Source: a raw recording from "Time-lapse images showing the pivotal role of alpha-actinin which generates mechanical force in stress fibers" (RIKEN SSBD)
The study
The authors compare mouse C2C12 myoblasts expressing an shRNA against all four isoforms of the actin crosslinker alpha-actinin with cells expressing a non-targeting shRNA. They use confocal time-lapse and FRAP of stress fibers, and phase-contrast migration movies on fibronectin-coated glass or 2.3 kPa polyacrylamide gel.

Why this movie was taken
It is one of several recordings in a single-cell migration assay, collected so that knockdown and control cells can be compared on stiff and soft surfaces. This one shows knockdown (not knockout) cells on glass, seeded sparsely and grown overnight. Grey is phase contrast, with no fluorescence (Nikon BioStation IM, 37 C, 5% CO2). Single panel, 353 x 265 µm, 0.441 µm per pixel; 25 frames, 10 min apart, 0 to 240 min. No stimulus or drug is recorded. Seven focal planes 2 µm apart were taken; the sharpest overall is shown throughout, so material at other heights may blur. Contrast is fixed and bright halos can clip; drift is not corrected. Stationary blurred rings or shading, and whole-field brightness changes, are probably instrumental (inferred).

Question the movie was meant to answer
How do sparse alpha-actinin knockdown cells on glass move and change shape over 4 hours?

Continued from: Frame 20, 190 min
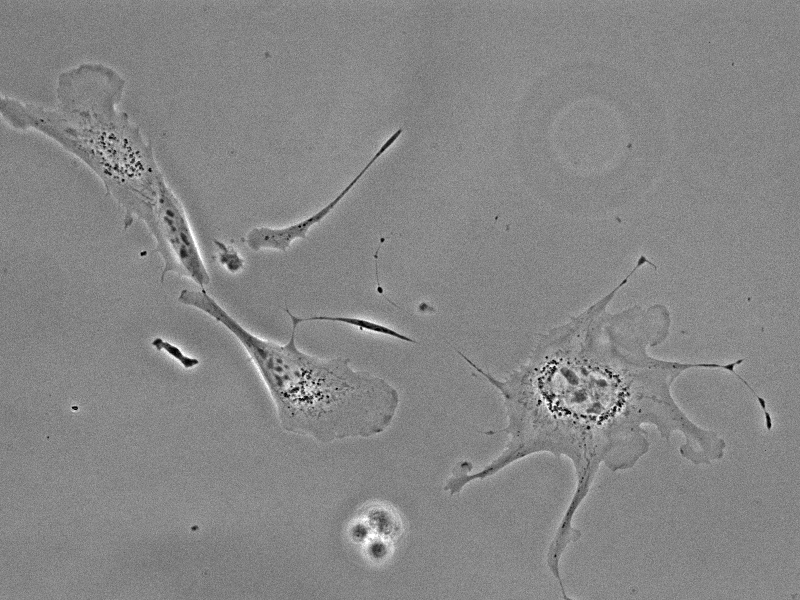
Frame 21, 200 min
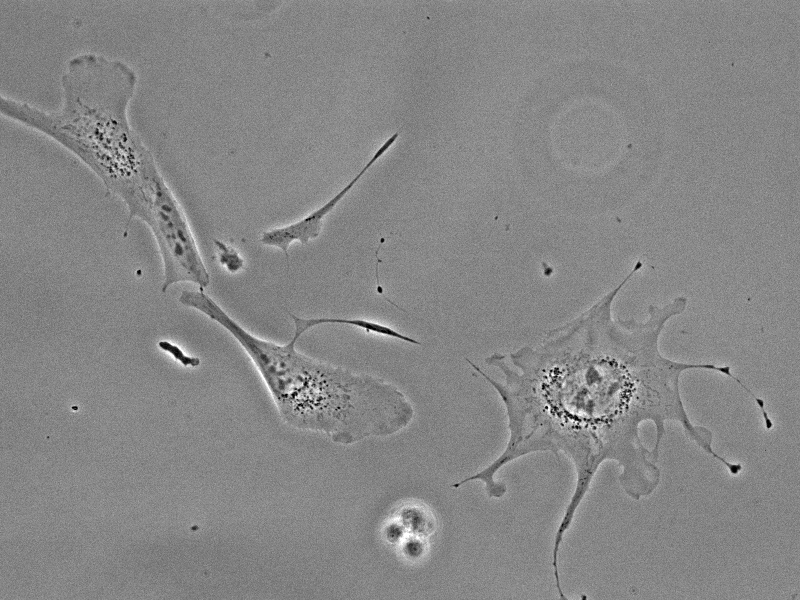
The second myoblast swings toward contraction along its right side: the broad upper lamella collapses within 10 min into ragged points with concave edges, and the right-hand lobe shrinks to a thread ending in a dark knob. Tips hold while the sheet between them withdraws, so myosin II tension probably outpaces Arp2/3-driven growth wherever adhesions are weak. Elsewhere the cell extends a lobe beside the downward process about 18 µm, leaving a rounded gap next to the right arm, raises ruffles by the left-hand process, and replaces the splayed lower-left tip with a point and side lobe. Its nucleoli rearrange again, but the nucleus moves only about 2-3 µm.

The left daughter broadens its second front and loses the neck below it, while its rear fills out with lamella to the old retraction spike, so the rear is spreading rather than releasing. The right daughter narrows its fan and advances about 7 µm, still anchored at the knob. The upper fragment withdraws its broad end about 6 µm.

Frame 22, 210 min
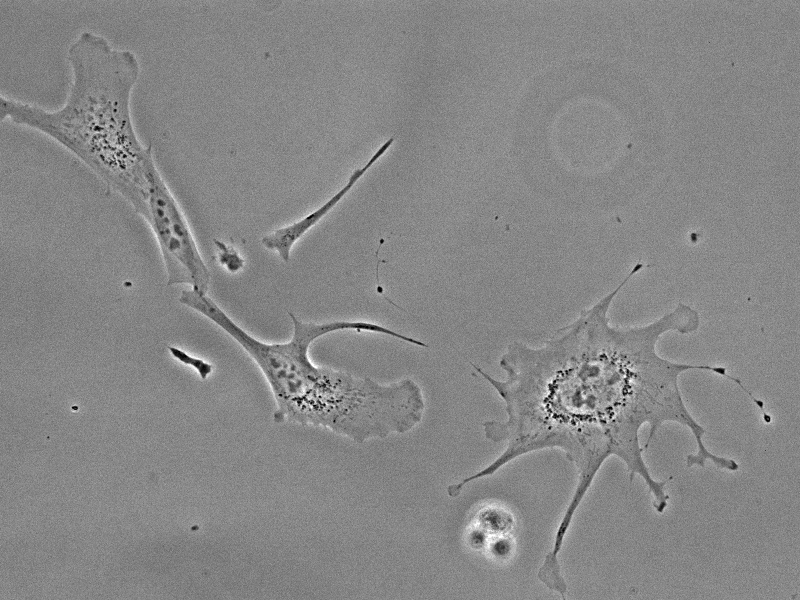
The right daughter now takes in the stranded fragment at its upper side, at least mechanically. The slim arm between them has widened into a broad sheet running smoothly into the fragment, whose thick middle has thinned. Lamella may be spreading along the fragment, or the two may have fused and be sharing cytoplasm; phase contrast cannot separate these. The daughter's front becomes ruffled and gains about 4-5 µm, while its lower rear margin draws in to a small anchored knob. Its tail still meets the sister, so abscission remains undecided.

The left daughter favours its second front, extending it about 9 µm. Its rear lamella stays spread across almost the same width, losing only the hooked end of its spike, so the rear is still held rather than retracting while the nucleus edges forward only a few micrometres.

The second cell collapses its newest lower lobe into a dark-tipped process, but re-spreads pads at upper right, at left and on the downward tip. Its nucleus stays put, so contraction was local, not a lasting switch. The lower stranded fragment shifts about 7 µm with a splayed end, either by continued anucleate motility or by rocking on loose attachments.

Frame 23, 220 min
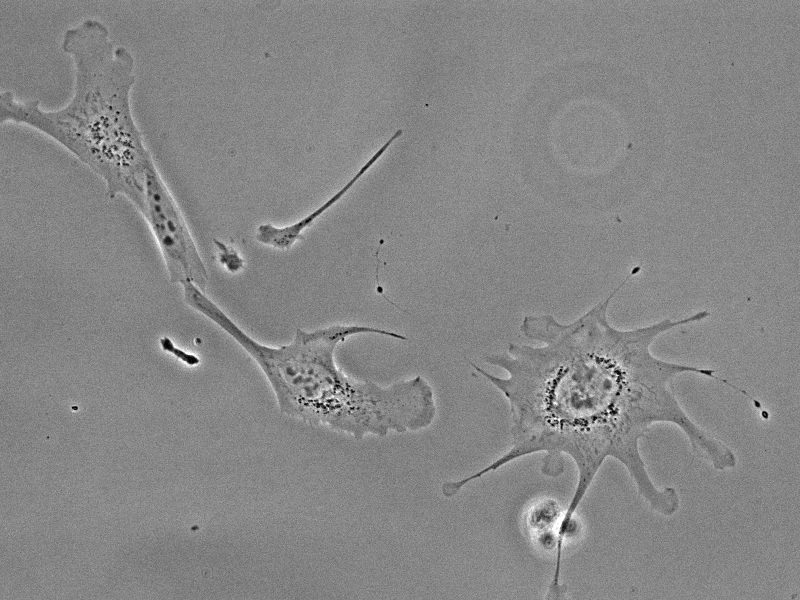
The right daughter is moving its whole body, not just its edge. Its front gains about 5 µm, and its granules and now clearly outlined nucleus advance roughly as far or slightly farther, while the lower rear knob disappears and the spread tail tip tapers. Rear contraction probably now keeps pace with protrusion, but the tip still meets the sister at the junction. The upper arm's far end draws in about 9 µm and several granules line its base. This fits cytoplasmic exchange with the old fragment, but they could be the fragment's own, so fusion remains unproven.

The left daughter splits its second front into two lobes and re-spreads the old tether arm, so neither front has won.

The second cell refills its lower-right processes with rounded lamella and sprouts lobes above and below, confirming the earlier collapse was reversible. Its downward process thins as the floating cluster drifts into overlap, though contact is uncertain. Its nucleus barely moves.

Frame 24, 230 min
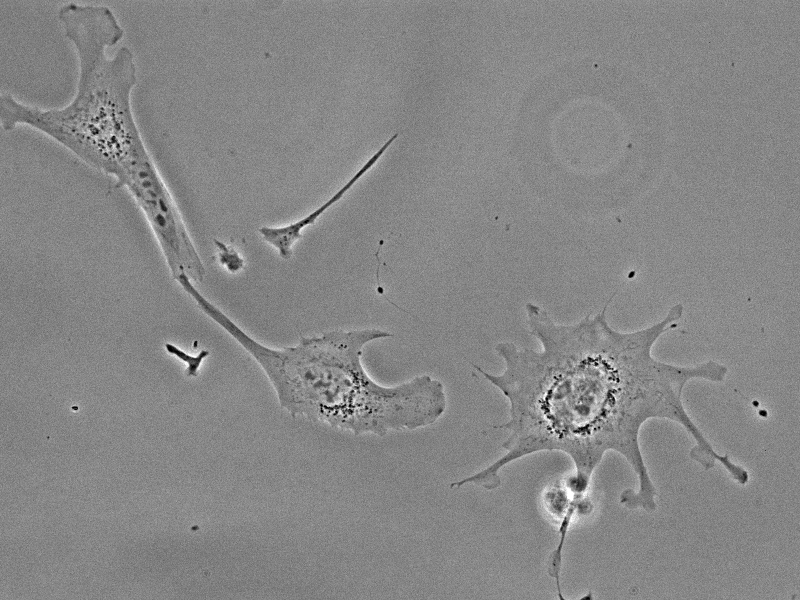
The left daughter now brings its nucleus forward: the nucleoli advance about 10 µm, far more than the granules (about 3 µm), while its upper front extends about 7 µm. Its rear tips hardly move, so the nucleus is being drawn along inside a still-anchored cell, probably by actomyosin forces, rather than carried by rear retraction. The right daughter's tail tip and the dark knob are pulled about 6-7 µm along this stationary rear, against that daughter's own direction of travel. This suggests a mechanical link to the moving body of its sister; whether it is a midbody bridge or adhesion remains unknown. The right daughter also moves its nucleus forward about 7 µm and absorbs more of its upper arm into lamella as the tip retracts.

The second cell's distal attachments thin. Its beaded right-hand strand fades to an isolated bead, so it has parted or become too thin to see, leaving knobs on the glass. An upper dark knob stays on a faint thread and creeps about 2 µm toward the cell, so that thread still bears tension. Its right arm re-spreads and another process lengthens, so the nucleus shifts only about 4 µm. The floating cluster turns and moves toward the cell along the thinning downward process, perhaps adhering to it.

The lower anucleate fragment becomes Y-shaped, evidence that it still remodels.

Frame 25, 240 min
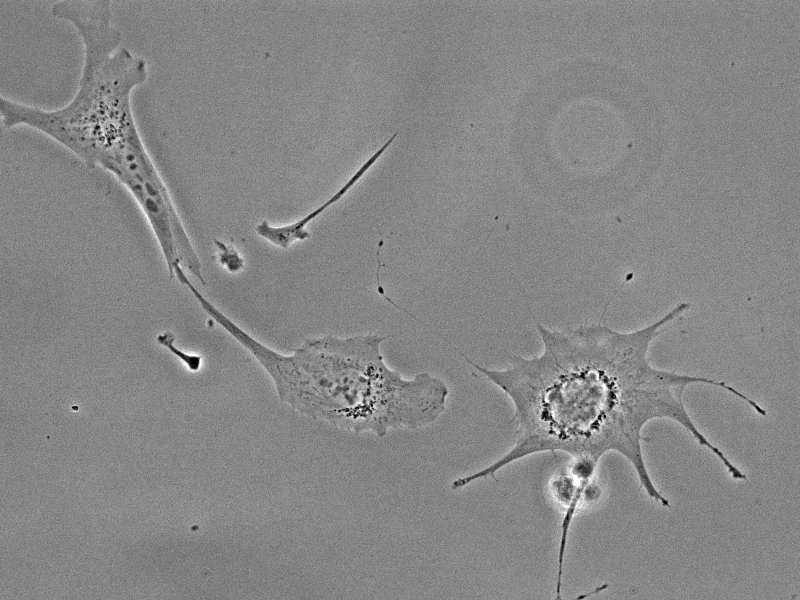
The second myoblast ends the movie in contraction around its whole margin, unlike the local collapse at 200 min. Within 10 min it loses most of its small lobes and pads, leaving concave edges, fine retraction fibers and dark-tipped processes. Tips hold while sheets withdraw, so myosin II tension probably now outpaces Arp2/3-driven growth everywhere. The rightward arm nevertheless reaches its old knobs again, about 26 µm beyond its edge 10 min earlier, probably along a residual strand, and a thread still joins the upper knob. The nucleus shifts only a few micrometres, but its nucleoli have faded to about half their earlier contrast. The first cell's nucleoli paled in the same way about 30 min before it rounded, so early prophase is plausible. The daughters' nucleoli remain dark in the same frame, which makes a focus error less likely, but thickening could contribute and the movie stops too soon to tell.

The daughters still migrate apart. Each nucleus advances about 7 µm; the right daughter's front nearly stalls while lamella fills its upper bay, so the body is catching up. Its tail tip is drawn a little farther along its sister's rear, whose tips stay put, leaving abscission undecided. Over four hours, these knockdown cells can protrude, divide and migrate, though the undivided cell barely travelled.

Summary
Crawling requires actin-driven protrusion, integrin grip on fibronectin and myosin II contraction to release the rear. Both myoblasts began multipolar, and opposing attached processes probably cancelled their pulls (0-50 min).

The first cell lost its nucleoli by 70 min and by 80 min had withdrawn its lamella and gathered its probable chromosomes into a band, while still tethered. The band sharpened into a probable metaphase plate at 90 min, and the cell had almost fully furrowed by 100 min. Three processes were stranded as fragments. Its daughters respread by 110 min and polarized in opposite directions by 130 min, with fan-shaped fronts and narrow rears. From 140 to 240 min their granule clusters advanced about 43 and 37 µm. Their nuclei trailed and caught up late (220-240 min), and their rears still met at a small dark knob, so abscission stayed undecided.

The second cell continually extended and withdrew lobes, but its nucleus ended only about 10 µm from its start. Its long left-hand thread parted at 180 min. Its right side contracted locally at 200 min and recovered; its whole margin contracted at 240 min as its nucleoli faded, possibly early prophase. The drifting cluster slowed as it overlapped this cell, but adhesion is uncertain.

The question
This movie answers the question partly. It clearly shows how these cells moved and changed shape. The undivided cell remodelled heavily but barely travelled (0, 100 and 240 min), whereas the daughters polarized and migrated at roughly 0.4 µm/min (140-240 min), judged by their granules. Long, thin, slowly released processes recur throughout, and lamellae collapse between anchored tips at 200 and 240 min.

The movie cannot say whether loss of alpha-actinin causes any of this: it has no control or soft-gel cells, few cells, a division that interrupts one track, and no view of stress fibers, adhesions or knockdown level. In two control movies from the same set, nuclei of three cells ended about 12, 28 and 90 µm from their starts and one cell also left beaded threads with knobs, so neither low travel nor such remnants are peculiar to this movie. Stationary debris shows that drift is below 0.5 µm.

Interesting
1. Division may reset polarity. A multipolar mother yielded two directional daughters while the undivided neighbour stayed put. Mitosis may clear competing adhesions, although sister repulsion or the old tether's guidance could also explain it; in other cells, daughters respread along retraction fibers (PMC7614879). The sequence is certain; the cause is not. Compare speed and front number before and after division in many knockdown and control cells, with paxillin and actin reporters.

2. Anucleate fragments kept remodelling for over two hours, and one may have been reabsorbed by a daughter (210-230 min). Local actin and myosin probably suffice; enucleated cells elsewhere can still polarize and migrate on flat surfaces (PMC7500557). I am confident of the remodelling but unsure of fusion. Test with Lifeact, actin or myosin inhibitors, and photoactivated cytoplasmic GFP to detect exchange.

3. The sisters' rears stayed together as their fronts diverged. A dark knob persisted at the junction from 160 min, and from 210 to 240 min it moved, with one tail tip, about 15 µm along the other sister's rear while that rear's tips stayed put. A midbody bridge pulled by the sister's body would fit; cell adhesion could too, so my confidence is only moderate. Image tubulin with a midbody marker, or cut the junction by laser and measure recoil.

